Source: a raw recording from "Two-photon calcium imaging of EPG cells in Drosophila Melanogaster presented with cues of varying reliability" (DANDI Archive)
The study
The authors image EPG head-direction (compass) neurons in head-fixed Drosophila walking on an air-supported ball, and ask how cue reliability shapes the head-direction signal and how cues are combined and learned.

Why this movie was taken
It is one of many recordings, not chosen for what it shows. Adult female fly 66 (60D05/GCaMP7f) sees a bright stripe rotating in open loop, independent of her turns; its speed, direction and position are not in the file. Two-photon imaging of EPG neurons in the protocerebral bridge, which runs across the frame; each half maps the full circle of directions. GCaMP7f brightens with calcium. Top: fluorescence, mean of 12 planes. Bottom: rise above each pixel's 20th percentile, smoothed; leftover brain movement shows here too, and steady signal is removed. 0 to 29.88 s, 138 frames (about 0.22 s each, two volumes averaged). Motion-corrected in plane; depth is lost; the view is rotated and may be mirrored. No scale or printed clock. Ball heading, listed each second to 27 s (cumulative degrees): 0 38 6 6 6 6 6 -24 -44 -48 -22 26 7 85 240 232 163 182 183 183 183 180 165 156 139 132 98 140.

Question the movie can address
How is EPG activity distributed along the bridge over time, and does it relate to the fly's turning while the stripe rotates independently?

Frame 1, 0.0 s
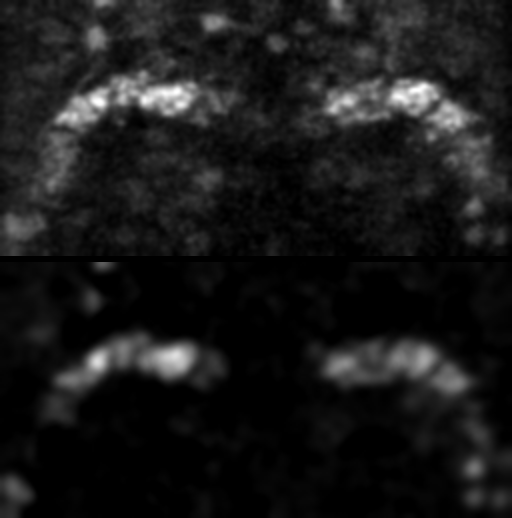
The EPG compass neurons form a ring attractor. Each takes input in one wedge of the ellipsoid body and sends an axon to one glomerulus of the protocerebral bridge. Neighbours excite each other through recurrent loops while broad inhibition suppresses the rest, so activity normally settles into one bump on the ring, which appears as two matching bumps, one in each half of the bridge. In other work, P-EN neurons push the bump when the fly turns, and inhibitory ring neurons, through plastic synapses, tie it to visual landmarks. Here the stripe rotates regardless of her steering, so the two signals can disagree, and the bump could follow her turns, the stripe, or a compromise.

At the start the compass is active in both halves. Calcium is high across several middle and inner glomeruli on each side and falls off toward the outer arms, and the rise above baseline shows the same pattern, so this is not just steady fluorescence. The activity is broad and uneven, with more than one peak per side, rather than a sharp bump. That could reflect a weakly settled heading estimate, or a bump in transit blurred by averaging two volumes and by slow GCaMP7f decay. One frame cannot separate these, or say what is driving the activity.

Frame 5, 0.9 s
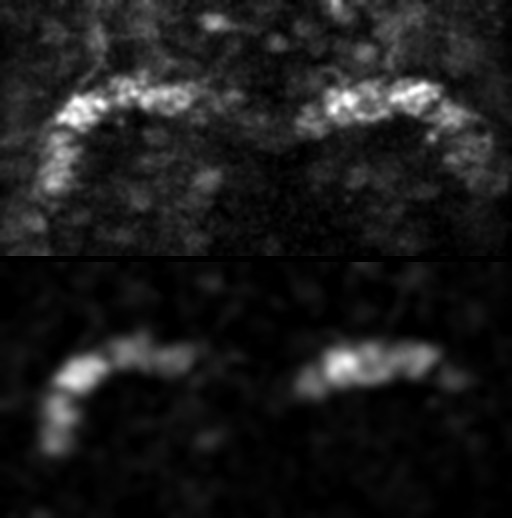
The compass signal is moving around the ring. In one half of the bridge, EPG calcium falls in the inner glomeruli and rises in the shoulder and outer arm, while in the other half it falls in the outer arm and rises toward the midline. Both halves therefore shift the same way along the bridge, as expected when two copies of one heading map move together, whereas a brain movement or overall brightness change would not redistribute activity like this. Most of the change comes after about 0.4 s, and activity remains several glomeruli wide. This favours the earlier "bump in transit" reading, though the inner peak fades as the outer one grows rather than sliding smoothly, and slow GCaMP7f decay would smear either process.

The ball heading changes by 38 degrees over this first second, and the shift is roughly one glomerulus or more (about 45 degrees each). P-EN drive from turning could explain it, but so could the rotating stripe acting through ring neurons.

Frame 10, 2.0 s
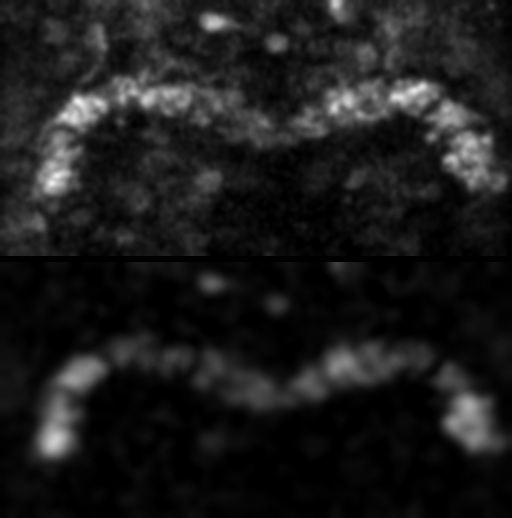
The heading signal reaches the edge of the compass map, then turns back. Until about 1.7 s EPG calcium keeps moving the same way. In one half it leaves the shoulder, stays high at the outer tip and rises near the midline; in the other the inner peak fades while the midline and outer arm brighten, the arm mostly between 1.3 and 1.5 s. The outer and inner ends of each half represent neighbouring directions, so activity at both is best read as one broad bump at the map's edge. By 2.0 s the shoulder and inner glomeruli recover, so the bump is swinging back, though it is still poorly confined.

The sampled ball heading goes from 38 back to 6 degrees over this second. The bump therefore does reverse with her, but about 0.7 s after the sampled peak. Calcium decay and once-per-second headings could account for part of that delay. The excursion since the start is at least three glomeruli, far more than a 38-degree turn, so the stripe, acting through ring neurons, is a plausible second drive. Spots outside the bridge also brighten while the tissue below it holds steady, so they may be EPG cell bodies sharing this signal rather than a sign of depth movement.

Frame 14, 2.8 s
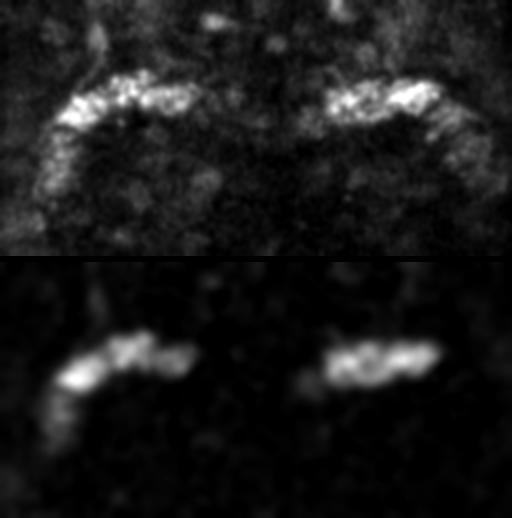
The compass retraces its path and settles into a clear ring-attractor state, with one bump in each half of the bridge and the glomeruli between them quiet. In the half whose outer tip was brightest, EPG calcium drains from the tip and builds in the shoulder and middle glomeruli. In the other half it leaves the midline and outer arm and builds through the middle to the shoulder. Both copies therefore move back off the map's edge, opposite to their outward movement, by roughly two glomeruli since 2.0 s. Most of the shift is done by about 2.6 s, after which the bumps hold, each two to three glomeruli wide. Local excitation and broad inhibition probably sharpen the pattern, and the earlier spread looks more like transit than a lost heading.

The sampled ball heading is 6 degrees at both 2 and 3 s, so there is no net turn during this return. It could be a lagged response to the preceding turn from 38 back to 6 degrees, which has the right sign but is much smaller than the shift. Stripe input through ring neurons is the main alternative, and a brief unsampled turn remains possible.

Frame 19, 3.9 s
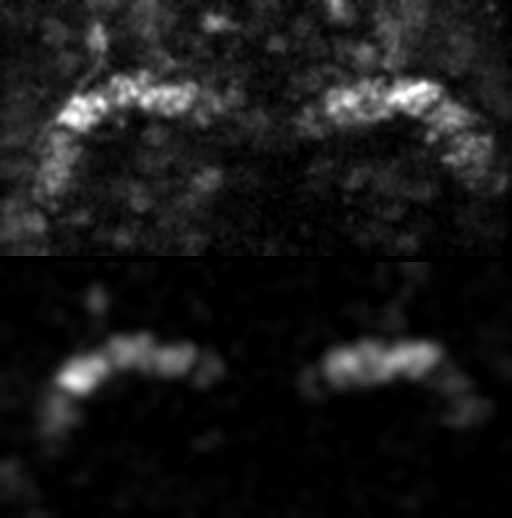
The compass holds its heading estimate for most of this interval, then the bump loosens. Until about 3.3 s a small drift continues in the earlier direction: in one half EPG calcium drains from the outer arm and rises in the inner glomeruli, while in the other the weight shifts from the inner end to the shoulder. The bumps then stay nearly still until 3.7 s. By 3.9 s their centres dim and both flanks of each bump brighten, so the ring holds a broader, weaker bump rather than a clearly displaced one.

The sampled ball heading stays at 6 degrees, so the hold fits a fly that is not turning, with recurrent excitation sustaining the bump. If the stripe was rotating steadily, the pause also weakens the earlier suggestion that the bump simply follows it. The late spread may be stripe input through ring neurons beginning to compete with the held heading, or reduced inhibition, though it rests on one frame and depth movement could contribute.

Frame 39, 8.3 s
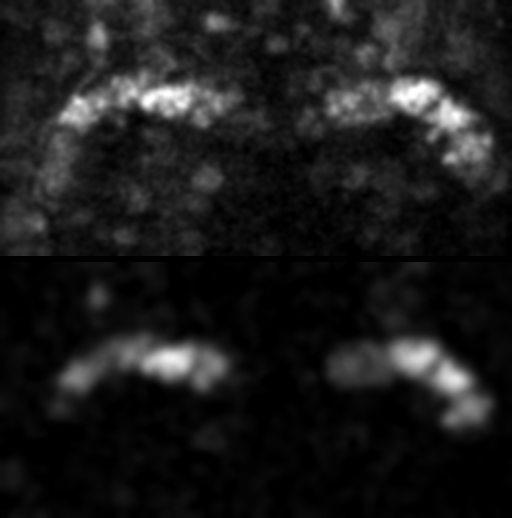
The compass first lets its heading estimate drift back toward the map's edge and weaken, then reverses it. From 3.9 to 5.5 s EPG calcium shifts about two glomeruli toward the outer arm in one half and the midline in the other, and its summed rise falls by half, although sampled headings stay at 6 degrees. The bump last reached this edge at 1.7 s. Part of the dimming may simply come with the position, since the glomeruli there also gave a weaker signal then. Part may be lost turning drive, because in other work bump amplitude varies with angular velocity (PMC5440168).

The return begins by about 6 s, and by 6.8 s the bumps are bright again. By 8.3 s they lie in the inner glomeruli of one half and the shoulder and outer arm of the other. The ball heading falls 50 degrees between 6 and 8 s, so P-EN drive probably contributes. However, the shift from 6.1 s is nearly three glomeruli (about 120 degrees), much more than the turn, so stripe input probably also acts. Reversal does not argue against this: in another fly shown a rotating stripe, the bump swings back and forth every 5.7 s while her heading wanders.

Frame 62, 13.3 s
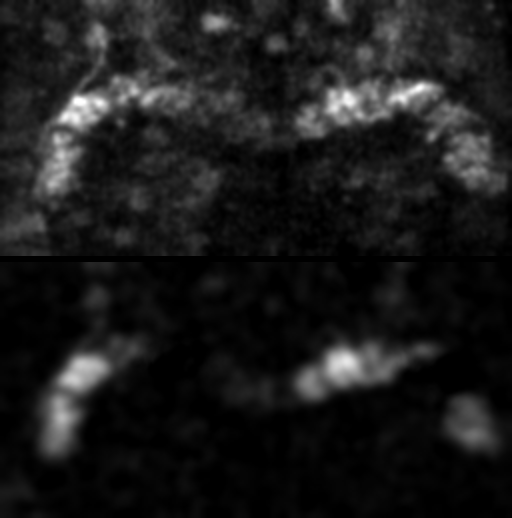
The compass swings back and forth in a rhythm that turning only partly explains. At 9.4 s EPG calcium lies in the outer arm of one half and extends to the midline in the other, at the map's edge. Both bumps then swing back almost three glomeruli by 10.3 s and stay there, bright and compact, to 11.1 s. They shift the opposite way, peaking at 12.0 s, then reverse again. By 13.3 s one bump sits in the shoulder and outer arm; its counterpart lies near the midline with a second patch at the outer tip, so the bump is again at the map's edge, approached from the other side.

The directions match the turns: heading rises from -48 to 26 degrees between 9 and 11 s, dips to 7, then climbs. The sizes do not. Most of the first return occurs while heading has risen only about 30 degrees, and the bump then holds as heading rises further. Bump activity has now reached the map's edge near 1.7, 5.6, 9.4 and 13.3 s, almost 4 s apart, through both still and turning periods. A repeating stripe input through ring neurons probably sets this rhythm, with P-EN drive adding to or opposing it.

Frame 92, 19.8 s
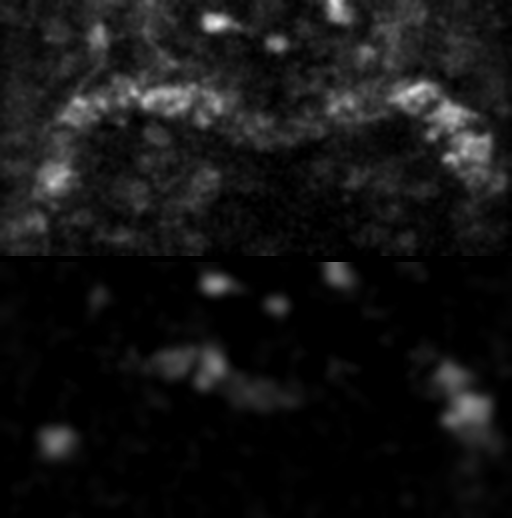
The compass largely ignores a large turn, then keeps cycling while the fly is steady. Between 13 and 14 s the ball heading rises 155 degrees, yet both bumps stay within about half a glomerulus of their place. From 14.2 to 15.7 s they sweep about three glomeruli the opposite way, bright and compact, although heading falls only 8 degrees before 15 s and then 69. They pause, shift further to the map's edge between 16.4 and 17.2 s against a small opposite turn, and hold until 17.9 s. By 18.5 s they have swung back more than two glomeruli, and by 19.6 s they have returned, much dimmer, with a patch at the opposite outer tip where the bump crosses the edge.

Sampled headings stay at 182–183 degrees from 17 s, so turning does not explain this last excursion. The edge visits at 13.3 and 17.4 s continue the spacing of about 4 s, which favours a repeating stripe input over aimless wandering. The bump is dimmer at 18.8 s than on earlier visits to the middle glomeruli, consistent with reduced turning drive. Spots outside the bridge brighten around 17 s with the bump at this edge, as at 9.4 s, so they may be EPG cell bodies tuned to that direction rather than signs of depth movement.

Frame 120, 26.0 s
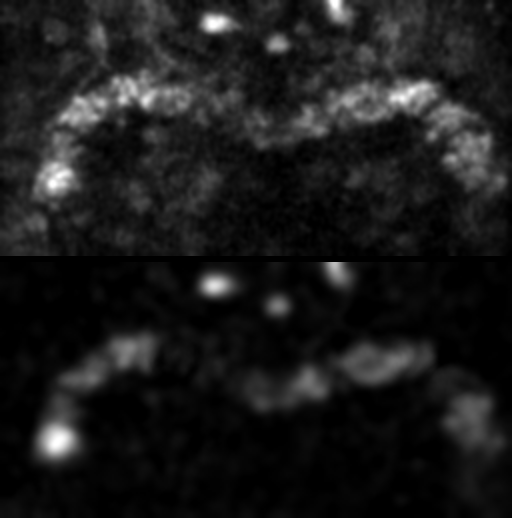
The compass recovers strength near the map's edge, jumps away and returns, with little relation to the fly's heading. From 19.8 to 22.0 s the bumps stay roughly in place while EPG calcium rises strongly in the outer arm of one half and the inner glomeruli of the other. Sampled heading begins falling from 183 to 165 degrees, which fits the idea that standing still contributed to the earlier fading.

Both copies then shift about two glomeruli by 22.7 s, through a broad state at 22.5 s with activity at old and new positions. They hold until 23.6 s, then swing back by 24.4 s. Sampled heading falls throughout, so turning alone cannot explain both directions. The middle position recurs about 4 s after the visit at 18.8 s, and the edge position about 4 s after 20.7 s, so a repeating stripe input can explain both movements.

At 25.7 s activity spreads over the map's edge, to the midline of both halves and the opposite outer tip. By 26.0 s it is broad and split, with that tip bright and a patch left in the former position. The bump is probably relocating across the edge during the faster turn (132 to 98 degrees), in the direction earlier falls in heading produced, though a jump is also possible.

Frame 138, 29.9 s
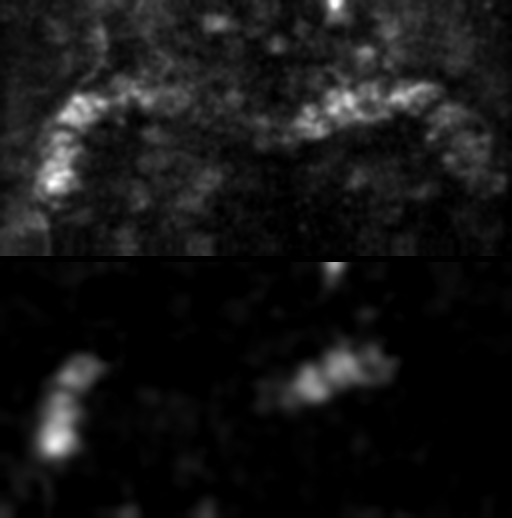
The compass resolves its split state into one bump per half, then moves it back toward the map's edge and holds it. By 26.6 s EPG calcium has gone from the isolated outer arm of one half and links the middle glomeruli to the shoulder there, while the other half is active from the middle glomeruli to the outer tip. This supports the relocation reading, with recurrent excitation and broad inhibition probably suppressing the losing patches.

By 28.6 s both copies move almost two glomeruli the same way, toward the outer arm in one half and the midline in the other, and their summed signal falls by nearly half. They then stay near there, apart from a small wobble around 29.2 s. Two of the spots outside the bridge fade as the bump leaves the direction at which they brightened, which fits EPG cell bodies better than a depth change.

Sampled heading rises from 98 to 140 degrees between 26 and 27 s, so P-EN drive could start the shift. No headings cover the rest. The return to the edge also falls about 4 s after the previous visit, so the repeating input may contribute. Overall, turning sometimes matches the bump's direction, but a rhythm of about 4 s, probably from the stripe, describes its position better.

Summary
EPG neurons encode heading as one activity bump on a ring. The bridge carries two copies, which moved together through most of the movie. Local excitation and broad inhibition probably keep each copy compact, while P-EN input from turning and ring-neuron input from the stripe can move it.

Activity began broad, reached the map's edge at 1.7 s, turned back, and settled into one bump per half by 2.8 s. It then alternated between the middle glomeruli (near 3.4, 7.2, 10.9, 14.8, 18.8, 23.1 and 26.8 s) and the map's edge (near 1.7, 5.6, 9.4, 13.3, 17.4, 20.7–21, 24.6–24.9 and 28.7 s), a cycle of about 3.9 s, with one extra smaller swing at 12.0 s. This continued through still and turning periods. A 155-degree turn at 13–14 s left the bump almost in place. Bumps were brightest at 14–16 s and dimmest near 5.6 and 20 s. They split at 26.0 s, re-formed by 26.6 s, moved by 28.6 s, and largely held to the end.

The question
The movie answers this partly. The distribution is clear: usually one bump per half, two to three glomeruli wide, with matched shifts between halves (2.8, 8.3, 29.9 s) and broad or split episodes (0.0, 2.0, 22.5, 26.0 s).

The relation to turning is weak. Shift direction fits turn direction in 13 of 18 one-second intervals with a turn of at least 5 degrees, but sizes do not match (second-by-second correlation about 0.4). The bump shifts over 80 degrees with flat heading (18–20 s) and moves both ways during a one-way turn (22–24.4 s). Similar positions also occur near headings of -48, 182 and 135 degrees (about 9, 17 and 24.5 s), so the offset between bump and heading is not fixed. The cycle of about 3.9 s, largely absent from the sampled heading, is probably the stripe's share, but stripe position is needed to confirm it.

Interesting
1. The bump seems to be paced by the stripe yet pulled back and forth instead of carried round. Other rotating-stripe recordings also show regular bump cycles: about 1.95 s in fly 64, 5.7 s in fly 63, and 5.8 s in this same fly. Periods near 1:2:3 could reflect different stripe speeds. Swinging rather than rotating could come from an irregular map from ring neurons onto EPG neurons, as a learning model predicts (PMC9729112), or from a part of the circle where the stripe is hidden. Confidence is moderate for the rhythm (it exceeds chance in a noise model, p about 0.02) and for its stripe origin. Test bump phase against the stripe log, then change stripe speed or use darkness.

2. Some relocations pass through broad or split states (22.5, 26.0 s), with old and new positions active together. Competing inputs may make the bump jump rather than slide. Confidence is moderate, since averaging and GCaMP7f decay can mimic this. Test with faster single-volume imaging and controlled stripe jumps.

3. Brightness depends on both position and behaviour. Visits to the map's edge are dimmer than neighbouring visits to the middle, so fading there is not by itself a weak bump. Compared at matched positions, the dimmest visits (5.6, 18.8, 20–21 s) come when sampled heading is flat or nearly so, in line with other work in which bump amplitude varies with angular velocity (PMC5440168). The visit at 3.4 s is an exception. Confidence is low to moderate. Test with forward and rotational ball speed, glomerulus-by-glomerulus normalization and a calcium-insensitive marker.

